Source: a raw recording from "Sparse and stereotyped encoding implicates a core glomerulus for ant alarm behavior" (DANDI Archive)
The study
The authors image odour-evoked calcium signals in the antennal lobe, the brain's first smell centre, of living clonal raider ants (Ooceraea biroi). They ask how alarm pheromones are represented across its glomeruli and how alike this is between individuals. Alarm pheromones, general odorants and a paraffin oil control were tested.

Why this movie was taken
It is one of many single-odour recordings, not chosen for what it shows, and may be uneventful. A worker, 92-99 days into adulthood, received 48% 4-methyl-3-heptanone, an ant alarm pheromone, from 2.3 to 7.3 s. Olfactory sensory neurons express GCaMP6s (ObirOrco-QF2, 15xQUAS-GCaMP6s), which brightens as calcium rises. Right antennal lobe; up is lateral, right anterior, though the picture may be rotated or mirrored. Two-photon maximum projection of 8 planes, 35-140 µm deep, 15 µm apart, so depths are merged; 40 volumes, about 1.2 s apart, 0-47.18 s; 0.385 µm per pixel. Left: fluorescence, dim planes brightened. Right: largest dF/F among planes against the first two volumes, black 0% or less, white +150%; falls are not shown. Sideways movement was corrected; remaining movement or depth drift can cause speckle, patches or bright edges. Bleaching was not corrected.

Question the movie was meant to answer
Does fluorescence in the antennal lobe change around the odour, and if so where, when and for how long?

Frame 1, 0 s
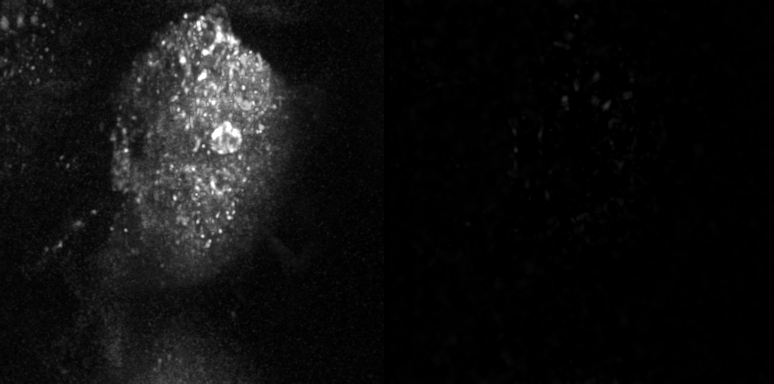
The antennal lobe is at rest, before the pheromone arrives. Olfactory sensory neurons have their cell bodies in the antenna and send axons through the antennal nerve into this lobe. There, axons from neurons thought to share a receptor converge on the same glomerulus and synapse onto projection neurons and local interneurons. Clonal raider ants have about 500 glomeruli, matching their greatly expanded odorant receptor family. GCaMP6s is driven through Orco, the co-receptor these receptors need, so the signal reports calcium in sensory axons and their terminals, the lobe's input rather than its output.

The axons fill an oval neuropil with granular signal and many bright puncta, probably varicosities, small axon bundles or some autofluorescent granules. Merged depths blur most glomerular borders, but one rounded glomerulus stands out, with a bright, patchy rim around a dimmer interior. Its high baseline could reflect dense innervation, strong reporter expression or raised resting calcium; it does not show that it responds to this odour.

The dF/F map is nearly black, with only scattered specks, as expected when the frame is part of its own baseline. From 2.3 s, 4-methyl-3-heptanone will test which sensory axons, if any, it excites, and for how long.

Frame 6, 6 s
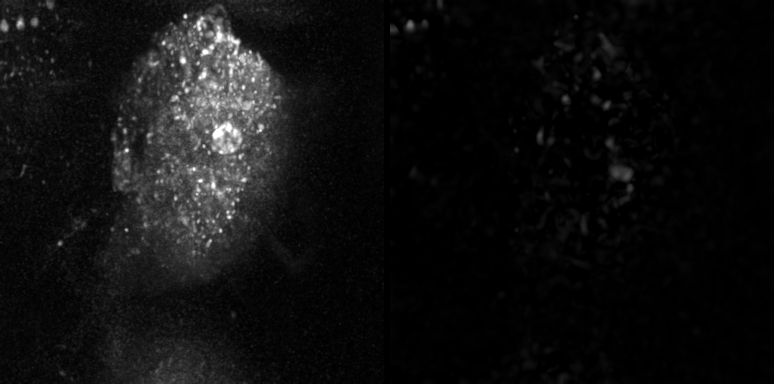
One small region of sensory input has probably begun to respond to the alarm pheromone. A compact, glomerulus-sized patch beside the bright-rimmed glomerulus cannot be told from the lobe's scattered signal at 4 s, begins to stand out at 5 s, and by 6 s is the strongest patch in the lobe, raised by about a fifth while the odour is still on. Receptors opened by 4-methyl-3-heptanone would depolarise their neurons, and spikes reaching the terminals would admit calcium through voltage-gated channels. The gradual climb could reflect odour build-up, sustained firing and slow GCaMP6s.

The scattered spots elsewhere are weaker evidence: they appear together at 2 s, include structures outside the lobe, and then hardly grow, which fits a small tissue shift, perhaps from the odour onset. Most of the lobe shows no clear rise, so any response so far is sparse.

The bright glomerulus shows no clear whole-glomerulus response. Its interior already looked fuller at 1 s, before the odour, so the earlier dim centre partly reflected imaging depth.

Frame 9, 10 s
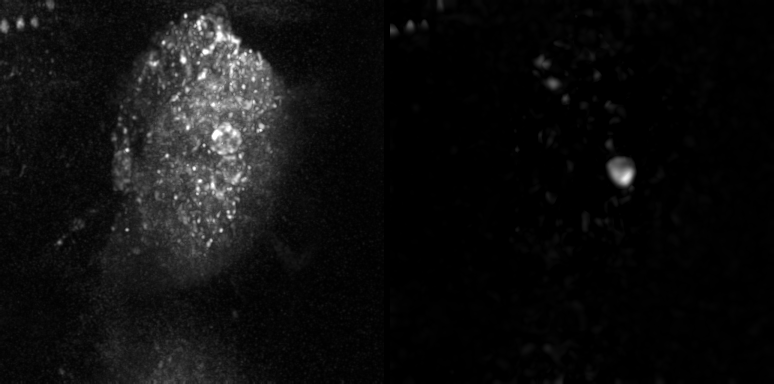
The alarm pheromone has strongly driven one glomerulus. Calcium in its sensory terminals climbs steeply, from a mean rise of about 20% at 6 s to 63% at 8 s, and is still creeping up at 10 s, at about 70%, more than 2 s after the odour ended. The responding area now fills a rounded, sharply bounded patch about 11-12 µm across, and a matching outline emerges in the fluorescence beside the bright-rimmed glomerulus. This makes the tentative response at 6 s convincing. The continued rise could reflect pheromone lingering in the antenna, continued firing or slow calcium clearance; these frames cannot separate them. One edge brightens most, perhaps because terminals are denser or background signal is lower there.

The bright-rimmed neighbour shows no matching rise, so the drive is not simply spreading across adjacent neuropil. Two small spots far from the main patch, each about 4 µm wide, rise alongside it between 6 and 10 s. Both also rise in the same places in another recording of this pheromone from the same ant, so they are probably weak input to other terminals, although tissue movement could still contribute. An arc near the lobe's edge flickers at 8 s only, which fits movement better.

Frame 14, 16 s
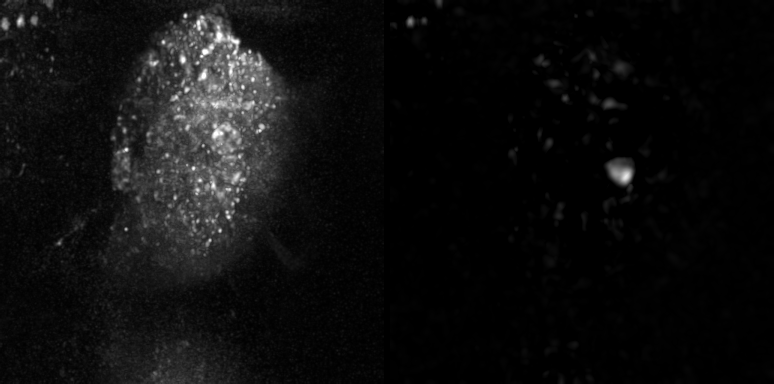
The driven glomerulus is holding its calcium high long after the alarm pheromone was switched off. Its sensory terminals peak near 11 s, almost 4 s after the odour ended, with a mean rise of about 77%, and still keep about four fifths of that at 16 s. GCaMP6-type indicators release calcium within about a second (PMC5138832), so the indicator alone would not hold the signal this long. Probably 4-methyl-3-heptanone lingers around the antenna or its receptors, or the neurons keep firing; slow calcium clearance could add to this. The active area keeps its sharp outline and its brightest edge, so excitation has not spread to neighbouring glomeruli.

Weak patches elsewhere multiply across the lobe at 15 s and partly subside at 16 s, which points to brief tissue movement rather than newly recruited glomeruli. The bright-rimmed neighbour changes differently: it dims steadily from about 10 s, losing roughly a sixth of its brightness relative to the rest of the lobe by 16 s, while its outline stays in place. Falling resting calcium could do this, as could gradual depth drift. Of the two distant spots, one falls to about half its 10 s level, as a brief weak input would, while the other stays faintly raised.

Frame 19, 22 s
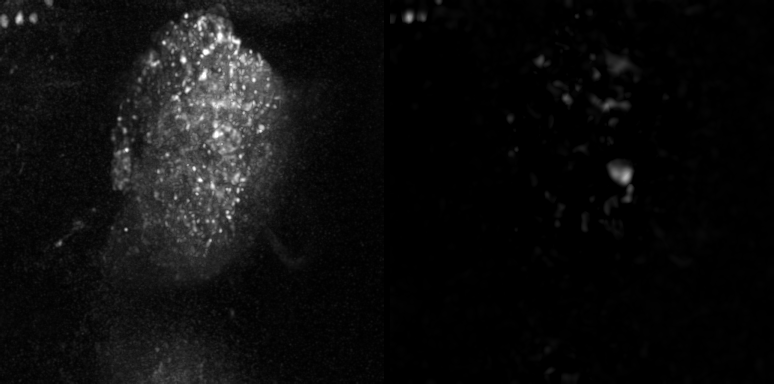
Calcium in the driven glomerulus is now slowly declining. Its sensory terminals dim unevenly, from a mean rise of about 61% at 16 s to 41% at 22 s, but remain the strongest signal in the lobe almost 15 s after the odour ended, so the fall is far slower than the 6 to 8 s rise. That asymmetry fits input that fades gradually, probably as pheromone leaves the antenna or its receptors, with calcium clearance adding a lag. The terminals do not all appear to recover alike: the brightest part loses about three tenths of its signal, the weaker flank more than half. Uncorrected bleaching could produce part of that difference, because the whole lobe has dimmed by about a tenth and the same loss removes more of a small rise.

The weak patches elsewhere now look more lasting than the 15 s surge suggested: a diffuse one toward the lobe's narrow end, a bar-like one and small fragments beside the driven glomerulus persist with little further growth. Structures outside the lobe also stay raised. Neither large patch behaves this way in this ant's other recording of the same pheromone, so a sustained tissue shift is likelier than late recruitment. The bright-rimmed glomerulus keeps dimming in place.

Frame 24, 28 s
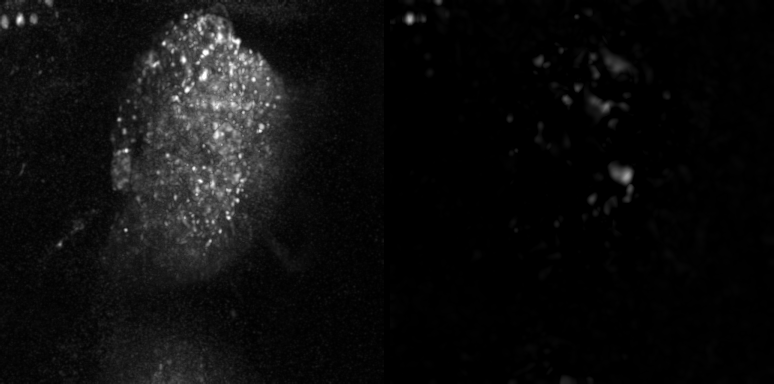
Calcium in the driven glomerulus is still raised about 21 s after the alarm pheromone ended, and its recovery has become slow and uneven. Its sensory terminals dim by about a third between 22 and 25 s, then the brightest edge regains about its 22 s level at 27 s before slipping again, while the weaker flank keeps fading, so the active area looks smaller by 28 s. GCaMP6s decay alone should not last this long, so residual pheromone or continued firing probably still feeds calcium into these terminals. The shrinkage could mean that weakly loaded terminals fall below detection first, helped by bleaching, but a changing depth could also trim the glomerulus. The rebound could be a small depth shift or a brief return of firing.

The bright-rimmed neighbour has lost about a quarter of its brightness relative to the rest of the lobe since the start, and its ring is faint, although its outline and brightest patch are still in place. That fits falling resting calcium, with gradual depth drift as the alternative. The bar-like patch broadens and the diffuse one holds or brightens modestly. Those two could carry late, weak input, but neither is tied to the odour, so tissue movement is likelier. No new glomerulus is convincingly recruited.

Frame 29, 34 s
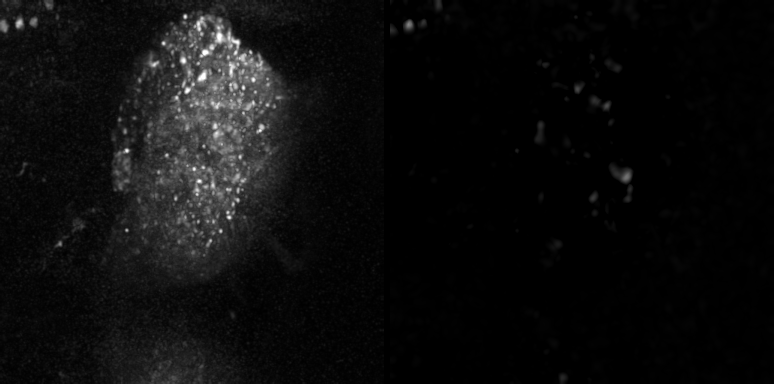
Calcium in the driven glomerulus is still falling slowly, yet it remains above baseline almost 27 s after the alarm pheromone ended. Its mean signal drops from about 27% to 16% between 29 and 34 s, and the active area narrows to a crescent along the edge that was always brightest. The terminals in the weaker part probably reach the detection limit first, sooner than they otherwise would because bleaching lowers the whole lobe, although a depth shift could also hide them. A tail this long still points to residual pheromone or continued firing, with slow calcium clearance adding to it.

The two weak regions that looked like possible late input now look more like tissue movement. The diffuse patch toward the narrow end nearly vanishes at 30 s, returns as a slanting streak at 31 s and fades again by 33 s, a drop and rebound too abrupt for calcium clearance. The broadened bar-like patch shrinks sharply between 30 and 31 s, leaving small fragments. One of the two early distant spots, the longer-lasting one, also drops sharply at 30 s, so part of its late signal may be movement. The response therefore still rests on one convincing glomerulus.

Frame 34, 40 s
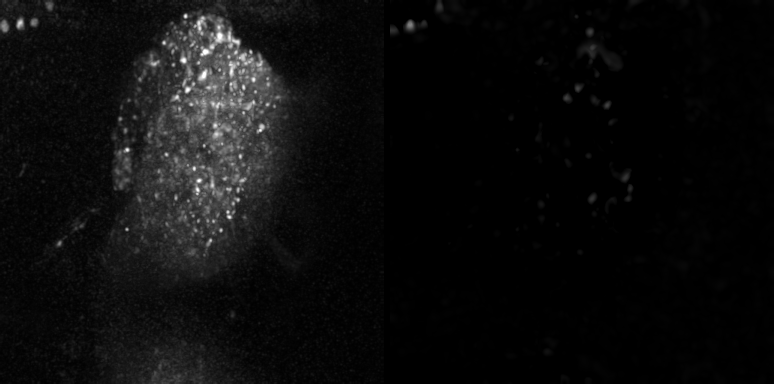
The driven glomerulus is nearing the end of its recovery, with a small calcium signal left almost 33 s after the alarm pheromone ended. Its sensory terminals dim gradually to 38 s, then the crescent breaks down to a faint remnant at 39 and 40 s, no brighter than several stray spots nearby. Fading input and calcium clearance probably explain the long decline. The quicker final step is probably not faster clearance: compared with the surrounding tissue, which shares its bleaching, the glomerulus shows no such step and is still roughly 5% brighter than at rest, about a fifth of its peak excess. Bleaching has therefore pushed a small real rise toward the map's cut-off, although merged depths make so small an excess uncertain.

A weak, irregular arc appears at the narrow end of the lobe within one volume at 35 s, then persists with a changing outline. Fresh calcium entry could rise that fast, but an onset almost 28 s after the odour, among bright structures whose edges readily produce false changes, makes tissue movement likelier than delayed recruitment. Structures outside the lobe also remain raised. No second glomerulus responds convincingly in this interval.

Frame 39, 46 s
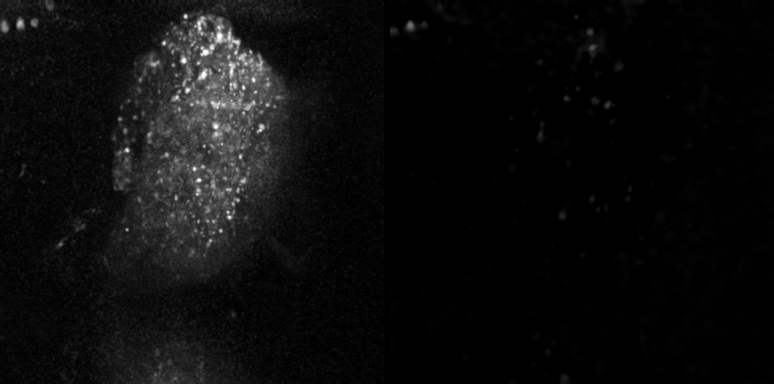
The driven glomerulus has returned close to baseline by 46 s, almost 39 s after the alarm pheromone ended. Its faint remnant fades steadily from 42 s and is essentially gone by 46 s; the specks that still flicker lie beside it rather than in it. The sensory neurons have probably lost their odour drive and cleared most of the calcium from their terminals. The lobe as a whole has dimmed by about a fifth since the start, so bleaching could hide a residue, but relative to its surroundings the glomerulus is also back within a few per cent of its resting brightness.

The arc at the narrow end of the lobe weakens at 42 s and then shrinks to small points that flare again at 44 s, and a small isolated spot appears abruptly at 42 s and weakens by 46 s. Neither follows the odour, and structures outside the lobe stay raised, so movement remains the better explanation.

Across the recording, 4-methyl-3-heptanone convincingly excites one glomerulus: calcium rises during the odour, peaks near 11 s, falls to half by about 22 to 23 s, and nears baseline after 40 s. Two small early spots are probable weak inputs. Inhibition would not appear in this map.

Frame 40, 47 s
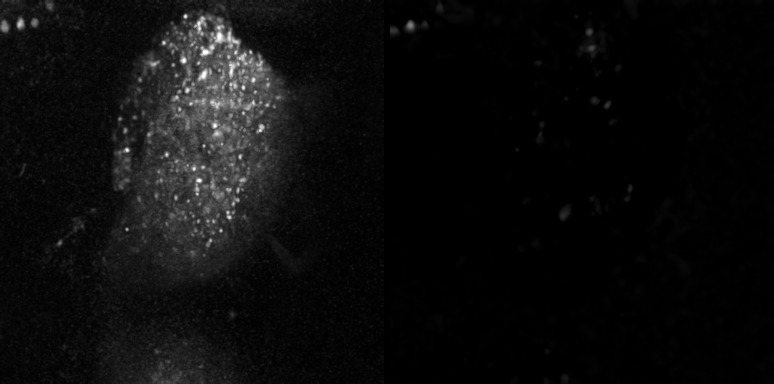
The driven glomerulus stays near its pre-odour level in this last volume, about 40 s after the alarm pheromone ended. No glomerulus-sized signal returns: the map holds only faint specks, and one small spot in the lobe grows slightly, within the flicker of the preceding volumes. The driven terminals have therefore probably lost their odour drive and cleared most of their calcium, with no sign of a delayed second wave. The lobe's overall fluorescence is about a fifth below its starting level, probably mainly from bleaching, so a small residue cannot be excluded.

The axons' fine texture differs no more between these two volumes than between any neighbouring pair, so nothing here suggests new activity or a fresh shift. Structures outside the lobe remain raised, as lasting displacement would produce.

The trial supports a sparse excitatory code for 4-methyl-3-heptanone in this ant, with one strong, long-lasting glomerular response and probably one or two weak ones. Other clonal raider ants about two months old show a similar count, a median of two responding regions (PMC11265976). The trial cannot exclude other weak inputs, inhibition or glomeruli beyond the imaged planes.

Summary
In the antennal lobe, axons of olfactory sensory neurons, probably sorted by receptor, converge on glomeruli and pass odour signals to projection neurons and local interneurons. GCaMP6s, driven through Orco, reports calcium in these axons, the lobe's input. At 0 s the lobe was at rest, with one bright-rimmed glomerulus conspicuous. After 4-methyl-3-heptanone came on at 2.3 s, calcium rose in one adjacent glomerulus, 11-12 µm across: it first stood out at about 5 s, was clear by 6 s and climbed steeply to 8 s. It peaked near 11 s, with a mean rise of about 77%, although the odour had ended at 7.3 s. It then fell slowly, reaching half at about 22 to 23 s, was a faint remnant by 40 s, and was near baseline by 46 to 47 s. Lingering pheromone or continued firing probably sustained it, with slow calcium clearance adding a tail. Two small distant spots rose alongside it and are probably weak inputs. Other weak patches came and went without following the odour, so tissue movement probably explains them. The bright-rimmed glomerulus dimmed steadily, for reasons the movie does not settle.

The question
Yes: fluorescence rises around the odour in one compact, glomerulus-sized region beside the bright-rimmed glomerulus. The rise is tentative at 5 to 6 s, unmistakable from 8 s, and lasts until about 40 s. The 0, 10, 28, 40 and 47 s frames show rest, strong response, prolonged tail, remnant and near-baseline. A second recording of this pheromone from the same ant shows the same glomerulus responding with a similar time course, and one of the two small spots rising and fading as it does here; the other spot also rises there, but more strongly and without fading. The exact duration is uncertain, because the lobe dims by about a fifth during the recording, which shortens the apparent tail, and depth may drift. Other weak inputs, inhibition and glomeruli missed between or beyond planes remain untested. The response is not unique to this compound: the same glomerulus also rises, more briefly, to 12% 4-methyl-3-hexanol in this ant. Without a paraffin oil trial, an effect of the air pulse or solvent is excluded only by inference.

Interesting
1. The driven glomerulus outlasts the odour by about half a minute. Its neurons may keep signalling that alarm is present, or pheromone may simply linger. The persistence is convincing and repeats in the same ant; its cause is not known. Recording antennal spikes while measuring odour with a photoionisation detector, across pulse lengths, would separate these.

2. The bright-rimmed glomerulus loses about a third of its brightness relative to the rest of the lobe, mostly after 9 s, so general bleaching alone does not explain it. Its outline stays in place through much of the fall, which fits falling resting calcium, but it is narrower than the plane spacing, so depth drift remains possible. It also starts bright and fades in this ant's other recording, where the fading begins before any odour response, so inhibition by the pheromone is not the simplest reading. Odour-free recordings, finer z-sampling and a calcium-insensitive red marker would test this.

3. One edge of the driven glomerulus stays brightest and is last to fade, and the pattern is similar in the ant's other recording. Terminals may differ in density or calcium handling, though bleaching and depth drift would also erase the weaker side first. I have moderate confidence in a fixed pattern and low confidence in true functional subregions. Repeated trials at finer depth, normalised to a structural marker, would decide.

